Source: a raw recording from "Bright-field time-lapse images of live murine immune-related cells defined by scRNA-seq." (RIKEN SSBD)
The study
Single live mouse cells were filmed in bright field, then isolated by an automated cell picker and profiled by single-cell RNA sequencing, which gave each cell its type. One set covers three cell lines (T cell, leukemia, hematopoietic progenitor), imaged as a mixture (inferred from the file name); another covers primary blood CD4+ T, CD8+ T and B cells.

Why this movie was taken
It is one of many single-cell recordings, collected to pair label-free images of live cells with a type defined by sequencing. This cell was assigned to the T cell line. Greyscale transmitted light, Nikon Ti2-E, 20x objective, one focal plane; there is no reporter, and brightness is optical contrast that depends on focus. 30 frames, 1 min apart, 0 to 29 min. The field is a 32 x 32 µm crop, 0.08 µm per pixel after 4x bicubic enlargement from 0.32 µm, so fine detail is limited. The crop appears re-centred on the cell in each frame (inferred), so travel across the dish cannot be read. Any other cell in view is of unknown type. No treatment or stimulus is recorded; medium, temperature and substrate are unknown. Contrast is fixed; no frames were dropped or averaged.

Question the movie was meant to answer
What do the outline, size and internal texture of a live T-line cell look like in bright field, and do they change over 29 min?

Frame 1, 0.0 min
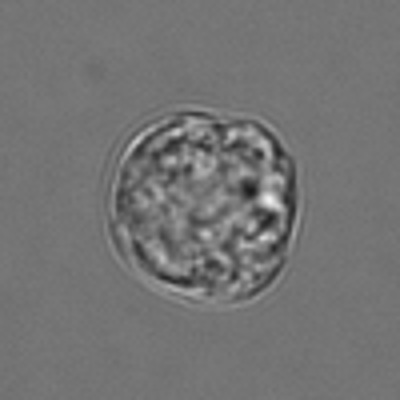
A T-line lymphocyte sits here alone and unstimulated as far as the record says. It is about 15 µm across, roughly twice the width of a resting mouse blood T cell, as expected of a cycling line that keeps building cytoplasm and organelles. In T cells generally, a large nucleus fills most of the volume, and mitochondria, lysosomes, Golgi and lipid droplets crowd into the remaining cytoplasm, often near the centrosome. An actomyosin cortex under the membrane holds the cell round in suspension; when the cell polarises to crawl, that cortex weakens at a front and contracts at a rear.

At the start, the cell is rounded, with no leading edge or uropod, so its cortical tension appears fairly even. The outline is not perfectly smooth: a shallow notch and low shoulders on one side suggest mild local bulging of the cortex. The coarsest, highest-contrast granules cluster on that same side, probably refractile vesicles or droplets in a thicker pocket of cytoplasm, while the finer-textured interior opposite is probably over an off-centre nucleus, though no nuclear boundary is resolved. The intact, sharply bounded edge suggests a living cell. The movie asks whether this shape, size and granule arrangement persist over 29 minutes without label or known stimulus.

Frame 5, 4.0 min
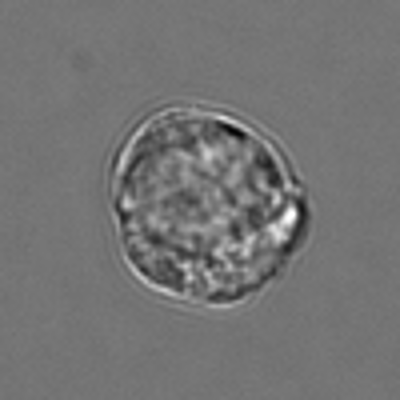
The T cell is actively reshaping its cortex, so the even tension I inferred at the start does not hold. The side that carried the notch keeps pushing out: a thin rim lies outside the cell body there at 1 min, and broader low bulges follow. By 4 min a bulge ends in a sharp step against the neighbouring membrane, and a small indentation marks the opposite side. Myosin-driven pressure probably pushes membrane out where the cortex is weak or detached, as in blebbing. Actin-driven ruffling is the alternative, and one-minute sampling cannot separate them.

The cell stays about 15–16 µm across, with no sustained front or uropod, so this is local remodelling without clear polarisation. A finer-textured, rounded region, probably the nucleus, now lies away from the bulge, while granular cytoplasm fills the pocket beside and below it. Organelles may have moved, or the whole cell may have rolled; focus shifts also alter rim and granule contrast.

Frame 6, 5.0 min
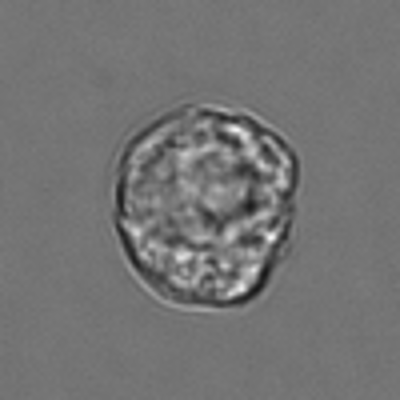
The T cell has pulled in the bulge that stood out at 4 min and now bulges just beside it. Where the step was, the edge is flattened to slightly hollow, with only a faint fringe of membrane outside it, while a broad shoulder rounds out on the adjoining stretch above a small notch. In Arp3-depleted mouse T cells, blebs take about 19 s to expand and 32 s to retract as cortex refills them, while control T cells showed none (PMC7028084). Loss of this bulge within a minute fits that cycle, but a whole bleb can also come and go between frames, and a folding ruffle or a small roll of the cell could look similar, so blebbing is only one candidate.

The coarse granular cytoplasm now spans one pole as a cap, with the finer-textured, probably nuclear, region above it, so the cell's internal arrangement largely persists. Most of the rim has turned dark, which means its height relative to the focal plane changed, so sharper granules need not mean new organelles. The activity stays on one flank, without a sustained front.

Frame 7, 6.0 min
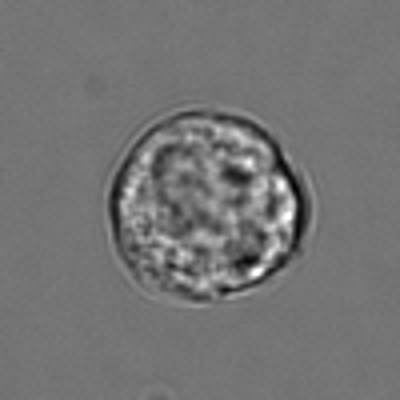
The T cell has become rounder, losing the flattened, slightly hollow profile of 5 min and measuring about 15.5–16.5 µm across, so the cortex has probably evened out much of its earlier distortion. Remodelling persists on the same flank: a shallow crescent of membrane stands outside the dark rim, ending in a tiny spur next to a straighter stretch of edge. This could be a new low bleb or ruffle, or the earlier shoulder seen from a different angle.

The second reading has only weak support. The shoulder, the notch beside it and the flat stretch seem to keep their order while shifting the same way around the cell, and the coarse granular cap may shift with them, as in a partial roll of a loosely attached cell. The interior as a whole, however, does not match a turned copy of the 5 min pattern better than unrelated minutes match each other, and the probable nuclear region does not clearly follow. A tilt out of the focal plane would escape that comparison, so local remodelling and rolling both stay open. No front or uropod has formed.

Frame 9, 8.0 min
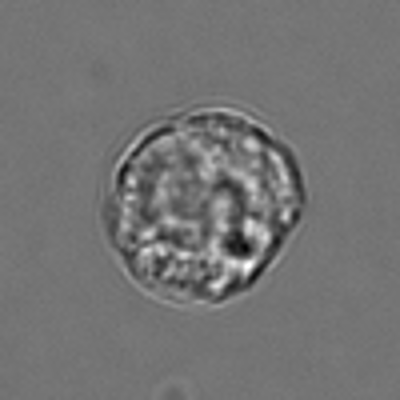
The T cell is now remodelling its cortex around much of its circumference, so my statement at 5 min that activity stays on one flank no longer holds. At 7 min a broad bulge fills out near the earlier crescent, with membrane standing clear of a faint inner boundary. By 8 min it has subsided into a lower shoulder, while a separate low dome sits beside a notch at the top and a thin crescent of membrane appears on the opposite flank. The edge next to the granular cap is flattened.

The granular cap and a dark body near the flattened edge stay in roughly the same places throughout, so a whole-cell roll cannot easily explain these changes. That shifts the balance back toward local membrane protrusion and retraction, probably blebs, although the inner boundary could also be a fold and ruffling remains possible. The cell remains about 15–16 µm across. With bulges on several sides, it still shows no stable front or uropod.

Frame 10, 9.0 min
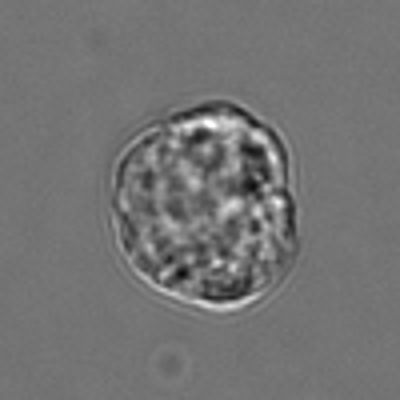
The T cell keeps deforming its cortex at several sites: one protrusion has grown while others appeared or subsided. The low dome beside the notch seen at 8 min now stands higher, with a thicker cap behind it. A new cleft indents the adjoining flank, and below it membrane bulges where the edge had been flattened. On the opposite flank the thin crescent is gone. Local cortical contraction with pressure-driven bulging would probably do this; ruffling remains possible. The cell is now elongated, about 15 by 17 µm, with no clear front or uropod.

The interior changes as strongly. The dark body near the flattened edge is no longer recognisable there, several dark spots lie near the cleft, and the granular cap is less distinct. So rapid a change probably reflects a partial roll or focus shift as well as organelle movement. The landmarks that argued against rolling at 8 min were therefore not stable, and rolling is again plausible.

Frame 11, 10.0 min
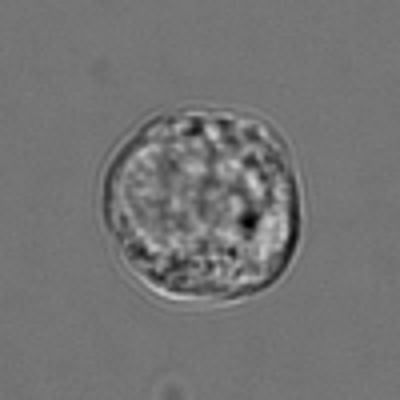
The T cell has drawn in its tall dome and lost the cleft beside it, while membrane now bulges smoothly along the flank where the cleft was. It is nearly round again, about 15.5 µm both ways, so protrusion and retraction roughly balance. The new bulge covers a pale strip with few coarse granules. In other cells, young blebs fill with fluid cytoplasm before large organelles enter, so this modestly favours blebbing over ruffling. On the opposite flank, a low crescent of membrane ends at a small notch. There is still no single dominant front or uropod.

Inside, a finer-textured region next to that crescent is bounded by a pale arc, probably the nuclear edge, with granular cytoplasm around its other sides. Coarse granules again line the lower pole, so the cap's fading at 9 min was probably partly a focus effect. A single dark body stands beside the pale strip, but it cannot be matched confidently to an earlier spot, and a partial roll remains possible.

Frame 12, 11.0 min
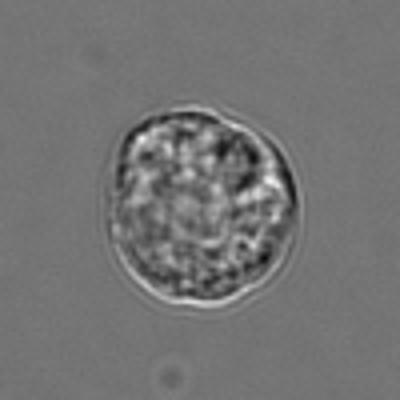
The T cell has redistributed its bulging again: the smooth bulge along the lower part of its flank has subsided, while a crescent of membrane now stands out higher on that flank, meeting a low dome at a shallow step. The opposite flank has lost its low crescent and flattened, and slight dents scallop the lower pole. The cell is a little elongated, about 15 by 16 µm, still with no dominant front or uropod. Cortical contraction, with cytoplasm pushed toward weaker stretches, would probably do this.

Granular cytoplasm now occupies much of the formerly pale strip, while a pale zone underlies the new crescent. Organelles entering an older bleb as another forms would fit, but so would one bulge shifting around the cell during a partial roll. The single dark body is gone from its place, with several dark bodies now clustered higher up. The pale arc near the opposite flank has vanished, and a short arc now borders a finer-textured central region. If both mark the nuclear edge, a roll or focus change is likely involved.

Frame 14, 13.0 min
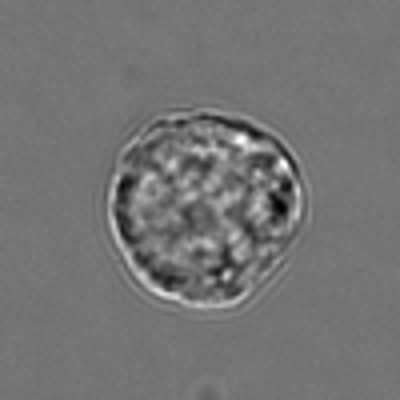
The T cell has gone through another short cycle of distortion and rounding. At 12 min its edge is lobed: a deep step separates two bulges on the flank that carried the crescent, membrane stands outside a pale inner arc on the same flank, and the lower pole juts out between a straightened edge and a notch. By 13 min the step and inner arc are gone and the lower pole is blunter, leaving one flattened stretch beside it. Outward bulging recovered within about a minute fits blebs being pulled back by new cortical actomyosin. The inner arc could be old cortex left beneath lifted membrane, but a fold would look similar.

The cell remains about 15.5 µm across, so it is probably redistributing cytoplasm rather than swelling. Without shrinkage or fragmentation, apoptotic blebbing is not supported. Dark bodies now lie against the formerly bulged flank and patches line the opposite edge, while the possible nuclear arc is lost; organelle movement, rolling and focus remain inseparable.

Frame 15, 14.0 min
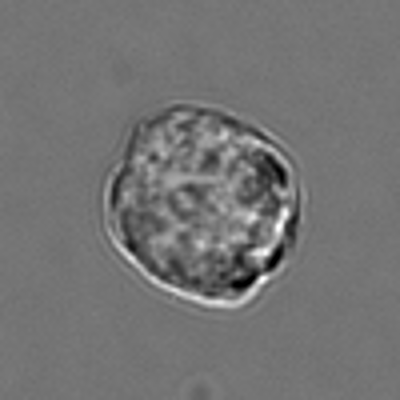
The T cell has left its brief rounded state and is bulging again at several sites, so the recovery at 13 min was only a pause. On the lower part of the flank that was flattened a minute ago, membrane now stands outside a sharp, high-contrast inner line and ends at a notch beside the angular lower pole. Membrane has probably lifted from the cortex there, with the line marking the old cortex, but a folded ruffle would look similar. Across the cell, a low crescent of membrane meets a stepped, inward-sloping edge below the broadened upper dome.

The cell spans about 16 µm, too small a change to show swelling, and opposing bulges still give no sustained front or uropod. The dark bodies have lost their earlier pattern: a band now follows the upper part of the newly bulged flank, and patches flank the inner line. Some may be shading from steep membrane folds rather than organelles. A partial roll or focus change could also contribute.

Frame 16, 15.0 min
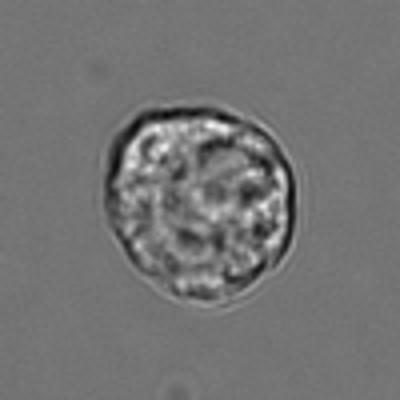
The T cell has smoothed the flank that was bulging at 14 min. The sharp inner line is gone, granular cytoplasm reaches almost to a continuous rim, and only a small step remains near the former notch. A bleb that was pulled back or filled as new cortex formed under its membrane would do this within a minute, and so would a fold flattening out. Across the cell, the stepped, inward-sloping edge has filled out into a broad shoulder that meets a flattened top, and the angular lower pole has rounded. The cell therefore still redistributes its cytoplasm, at about 15.5 by 16 µm, without a clear front or uropod.

Dark bodies now lie through the interior and partly surround a smooth oval patch in the upper half. That patch could be part of the nucleus or a large vacuole. The rim is thick and dark around the new shoulder but faint at the lower pole, so the cell's edge probably lies at different heights around it. A change in height or focus may therefore expose some of this texture, and organelle movement cannot be assumed.

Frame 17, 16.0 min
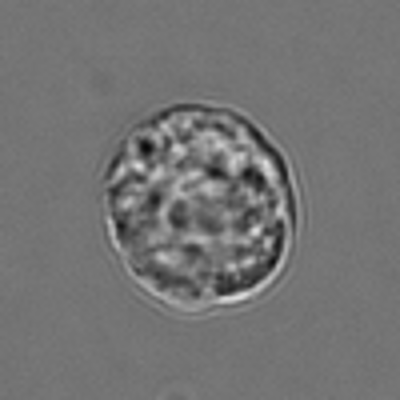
The T cell has reshaped parts of its edge while keeping most of its outline, and it shows no move toward polarity. The flattened top has rounded into a low dome and the angular shoulder beside it has eased into an even curve. The lower flank has filled out past its small step, so the lower pole, which already stood out at 14 and 15 min, still bulges, with a shallow notch now dividing it into two low lobes. A thin sliver of membrane lies outside a pale inner line just above that filled flank, either a slight bleb or a fold. At about 15.5 by 16.5 µm, the cell still appears to redistribute cytoplasm rather than swell.

The smooth oval patch of 15 min is no longer recognisable, which weakens the idea of a large, stable vacuole. A pale arc now partly encloses a finer-textured central region with two diffuse dark bodies, possibly the nucleus with nucleoli. A compact dark granule stands where a curved dark feature lay under the old shoulder, perhaps the same organelle. The lower rim has turned bright, so focus or a partial roll may explain much of this.

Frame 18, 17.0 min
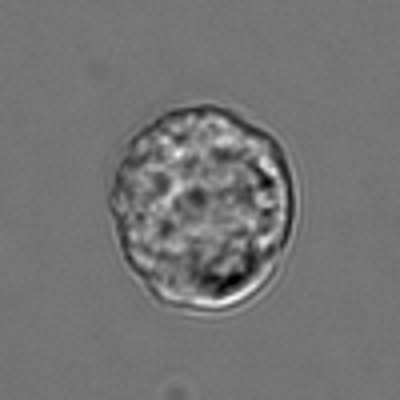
The T cell now largely holds its shape: its outline changes less than in most earlier minutes, and the bulge at the lower pole persists. The notch that split the pole is gone, and one low bulge spans it, with a pale crescent beneath the membrane bordered inside by a thick dark band. This could be a broad bleb over older cortex or packed organelles, or steep membrane curvature shading the cytoplasm. The pole has stood out in each frame since 14 min, longer than the roughly 50 s blebs measured in Arp3-depleted T cells (PMC7028084), so it is probably a renewed or slower bulge. The adjoining lower flank has drawn in to a small step, a shallow dip separates the upper dome from a fuller shoulder, and a tiny bump appears on the opposite flank. The cell is about 15 by 17 µm, elongated but without a clear front or uropod.

The compact granule near the old shoulder is no longer recognisable, so it is not a dependable landmark. A diffuse dark body persists in the finer-textured centre beside a shortened pale streak, modestly supporting a nucleus with a nucleolus there. Focus or a partial roll may explain the other internal changes.

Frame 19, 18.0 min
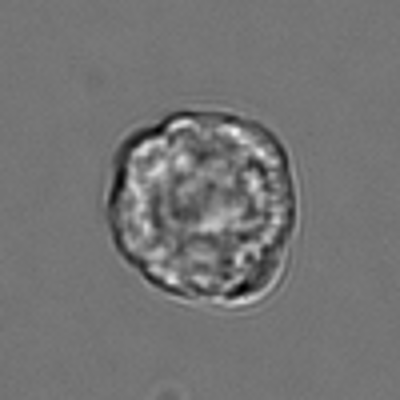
The T cell has concentrated its persisting lower bulge into a narrower lobe to one side of the pole and raised a new low one on the opposite upper flank. The lower lobe is smooth and nearly granule-free outside a ragged granular border. The upper one is a smooth crescent of membrane outside a pale, scalloped line, ending at a notch beside the top dome. Membrane lifted from the cortex and filled by fluid cytoplasm, with organelles held back, would look like this. The upper crescent could be such a young bleb; the lower lobe occupies a pole that has bulged for several minutes, so a single short bleb explains it less well than repeated blebbing at one weak site or a lasting fold. The earlier dip beside the dome and the tiny side bump have smoothed out. At about 15.5 µm both ways, the cell is rounder, without a clear front or uropod.

The thick dark band at the lower pole has shrunk to a patch along the lobe's inner edge, so it was probably partly shading rather than packed organelles. Curved streaks now partly enclose the finer-textured centre, consistent with a nucleus, but its previous dark body is no longer distinct. Focus or a partial roll could contribute.

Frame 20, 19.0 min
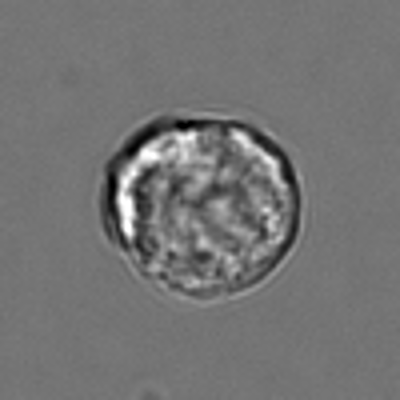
The T cell has drawn in its narrow lower lobe and spread the bulge on the opposite upper flank. Where the lobe stood, granular cytoplasm now approaches a smooth, even edge, as expected if new cortex formed and contracted under a bleb, although a fold flattening out would look similar. The upper crescent now runs farther down the flank and ends in a thin flap at a small step, while the notch beside the top dome has smoothed away. Membrane probably peeled farther from the cortex there, or a ruffle widened. The cell is now about 16 µm across and 15 µm tall, so cytoplasm seems to be redistributed without swelling or a clear front or uropod.

The scalloped line inside the crescent has become a thick, continuous one, and a similar line strengthens on the other upper flank where no bulge is evident, so focus probably contributes. The streaks around the finer-textured centre have broken into mottling, leaving the nuclear boundary unresolved; a partial roll remains possible.

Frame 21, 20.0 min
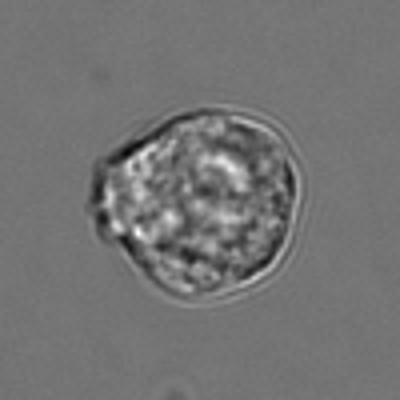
The T cell has gathered its scattered bulging into one dominant protrusion, its clearest asymmetry so far. The broad crescent of 19 min has narrowed into a blunt, lobed projection on the same flank, its tip more than 1 µm beyond the cell's average radius; nearly straight edges taper toward it, while the opposite pole is smoothly rounded. The cell is now about 17 by 16 µm. Cortical contraction beside a weak site could funnel cytoplasm into it. Granular cytoplasm reaches well into the taper, so this is more than an empty bleb or thin ruffle. The flank has been rising since the last frame, which is slow for the blebs of under a minute recorded in other T cells (PMC7028084).

Two faint background specks shift together by a little over 2 µm toward the rounded pole, but in the minute before they shifted nearly as far the opposite way. Even if they are fixed to the dish, the cell has mostly returned to where it was rather than advanced toward its projection. The shape alone could be an early front or a large bulge, and one frame cannot show lasting polarity.

A pale arc again borders a finer-textured central region, possibly the nucleus. The far rim has turned bright, so focus probably contributes to this view.

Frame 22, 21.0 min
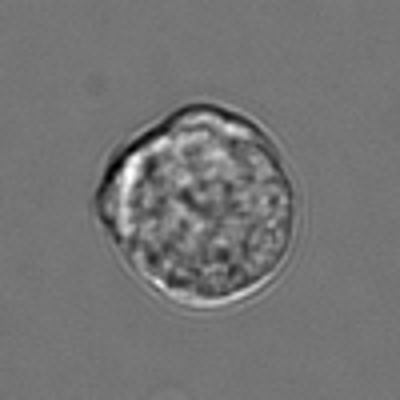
The T cell has withdrawn most of its dominant projection, so the asymmetry at 20 min was transient and not the start of lasting polarity. Only a low, pointed cap remains, and a smooth pale line now separates it from the granular cytoplasm that had filled the taper. The line could be new cortex that contracted behind the old lobe and pushed organelles back, or a fold left by the shrinking projection. Meanwhile, a low dome has risen at the top, where a thin dark line separates its smooth outer crescent from the interior, probably a young bleb. Pressure relieved at one weak site and vented at another would link the two changes. The cell is about 16 µm both ways.

The background specks move only about half a micrometre relative to the cell, so its displacement did not reverse along with the projection. Shifts of 2 µm or more also came at 8–9 and 11–12 min, when no such projection stood out. They are more likely jostling or stage error than crawling, so there is still no case for a front. The nuclear arc has dissolved into mottling; focus or rolling may contribute.

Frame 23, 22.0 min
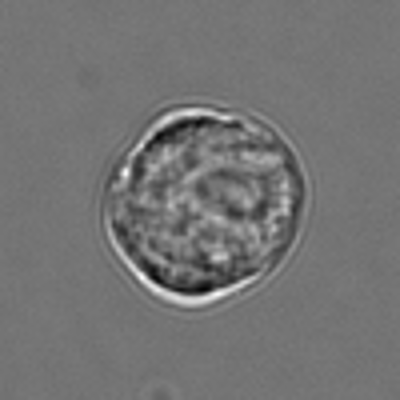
The T cell has absorbed both bulges of 21 min into a broader outline and now pushes out on the opposite upper flank. The pointed cap has sunk to a low shoulder, the smooth line behind it has gone, and mottled cytoplasm again reaches nearly to the edge there. Rebuilt cortex drawing in the last of the lobe would do this, as would a fold flattening out. The top dome has merged into an even curve that ends at a small step, beyond which membrane rounds outward over a faint inner border, probably a broad, low bleb. The lower edge on that side has straightened. At about 16 µm both ways, the cell is again displacing cytoplasm without swelling or holding a front.

Pale and dark arcs now outline an oval region beside the centre, with dark bodies along its lower border. It is smaller than the whole nucleus expected in a cell this size, so it may be part of the nucleus. The rim has turned mostly bright, so focus probably helped reveal it.

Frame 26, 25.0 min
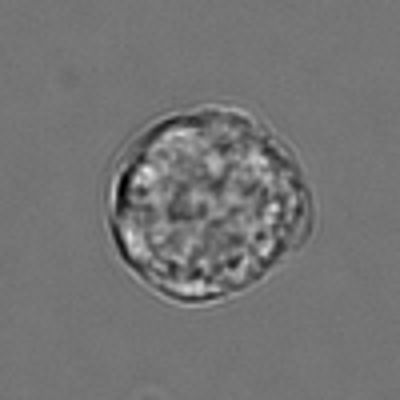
The T cell has run another fast round of local bulging, moving its protrusions around without settling on a front. The broad upper-flank bulge of 22 min fades as a narrow knob rises at the top at 23 min. By 24 min a cleft splits the top into two low domes, and at 25 min one low dome remains. On the nearby flank, a thin membrane crescent at 24 min becomes a clear flap outside a dark inner border, ending at a step. Membrane peeling from the cortex would probably do this; a ruffle is still possible.

The cell stays about 16 µm across, and the background specks shift back and forth, so directed crawling is not supported.

The oval of 22 min has not persisted as a recognisable outline, weakening its reading as part of the nucleus. Granules now line the lower pole and the flank near the flap, around a finer-textured centre. This fits a central nucleus with organelles crowded at its edge, although the rim's contrast changes mean focus or rolling may contribute.

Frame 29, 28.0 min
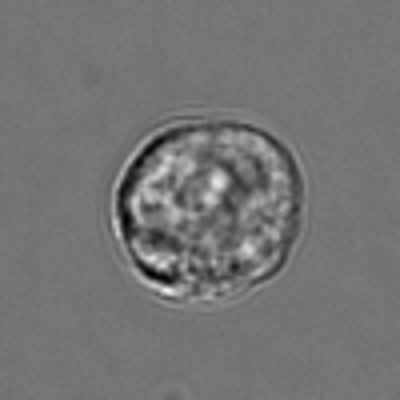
The T cell has traded its flap for another short cycle of rounding and bulging, so its cortex keeps yielding and recovering without choosing an axis. By 26 min the flap of 25 min is drawn in and the cell is about as round as it has been, some 15.5–16 µm across. At 27 min a pale strip of membrane stands outside a dark inner border on the opposite upper flank, the edge across the cell is straightened below a sharp step, and the body is stretched to about 16 by 14.5 µm. By 28 min that strip has smoothed out and the body is rounder again, leaving a low bulge at the lower pole between small steps. Recovery within a minute again fits bleb retraction, although folds remain possible. The cell is about 15 µm both ways at 28 min; its outline looks slightly smaller, but one focal plane cannot show a loss of volume. The background specks again shift back and forth, giving no case for crawling.

Granules extend into the lower bulge, as expected of an older bleb or packed cytoplasm. A pale central ring at 26 min gives way to two bright bodies by 28 min, probably through focus or rolling, so neither identifies the nucleus.

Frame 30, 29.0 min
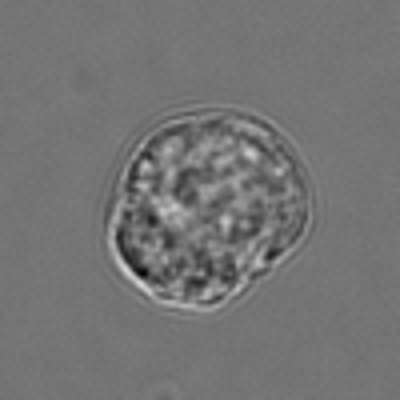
The T cell ends the recording distorted again, so the rounding at 28 min was another pause. The low bulge at the lower pole has become a blunt corner. The adjoining lower flank, convex a minute ago, is now straight to slightly hollow, with short folds and a dark body just inside it. Across the cell, a smooth crescent of membrane lies outside a dark inner line on the upper flank, and a shallow notch tops a bulge on the opposite side. Local cortical contraction that pushes cytoplasm toward weaker stretches would do this; the crescent is probably a low bleb, though a fold is possible.

The cell is about 14.5 µm across the flattened flank and 16.5 µm along it, its most elongated outline so far, and still lacks a clear front or uropod. The paired bright bodies are no longer recognisable and the rim contrast has changed, so focus or rolling contributes. Over 29 min, the outline changed repeatedly while its width stayed between about 14.5 and 17 µm and its area within a few percent of the mean for most of the time, without sustained polarity; internal texture changed too, but organelle movement cannot be isolated.

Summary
This T-line cell repeatedly deforms its surface without settling on an axis. In other cells, an actomyosin cortex contracts around the cytoplasm and membrane bulges where it detaches; new cortex then pulls the bulge back (PMC9337749). Many shape changes here fit that cycle, but neither actin nor myosin was labelled, and ruffles or rolling could look similar.

The cell began nearly round with a shallow notch at 0 min. Bulges first appeared on that flank (1–5 min), then at several sites (8–9 min), including a tall dome and a cleft at 9 min. Its roundest later states, at 13 and 26 min, were brief. Between 14 and 18 min the shape was steadier: the lower pole stayed bulged, ending as a smooth lobe that was drawn in by 19 min. The strongest asymmetry, a blunt, granule-filled projection, rose on another flank from 19 to 20 min, was mostly withdrawn by 21 min and gone by 22 min. Bulging resumed, and the cell ended at its most elongated at 29 min. It did not visibly divide, fragment or shrink, and it shows no net travel beyond about 1 µm relative to a faint background speck.

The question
The movie answers this partly. The outline is clear: roughly round with low lobes, notches and steps. On average it keeps little resemblance after one minute and almost none after three, apart from 14–18 min. Width ranges from about 14.5 to 17 µm (17 µm at 9, 17, 20 and 23 min), yet outline area varies by only about 2%, so there is no evident growth or shrinkage, although one focal plane cannot give volume. The texture is coarse and granular around finer-textured areas, and consecutive minutes generally resemble each other no more than distant ones do. In another T-line cell of this set a round internal body stays recognisable for many minutes, so the imaging itself does not force this loss. Rolling, changing cell height, focus and organelle movement remain candidates, and no nuclear boundary could be followed. Two other T-line cells also keep reshaping their edges, so a restless outline may be common in this line, but three cells cannot make it a signature.

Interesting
First, the large projection rose and fell over about 3 min (19–22 min), whereas blebs in Arp3-depleted T cells last about 50 s (PMC7028084). It could be a failed attempt at polarity, a slow bulge or repeated blebbing at one weak site. I am sure of the shape change, unsure of the cause. Filming F-actin and myosin every few seconds, with and without a myosin or Arp2/3 inhibitor, would help separate them.

Second, bulges move around the cell while its area barely changes, as if pressure relieved at one site is vented at another. I am moderately confident of redistribution, less of the pressure link. Fast three-dimensional membrane imaging could test whether volume is conserved and bulges alternate.

Third, some bulges are smooth and granule-poor (10 and 18 min), whereas the 20 min projection is granular. Old cortex may hold organelles back until a bulge matures, but folds or focus could mimic this; confidence is low. Labelled membrane, cortex and mitochondria would show whether organelles enter after the cortex breaks down.

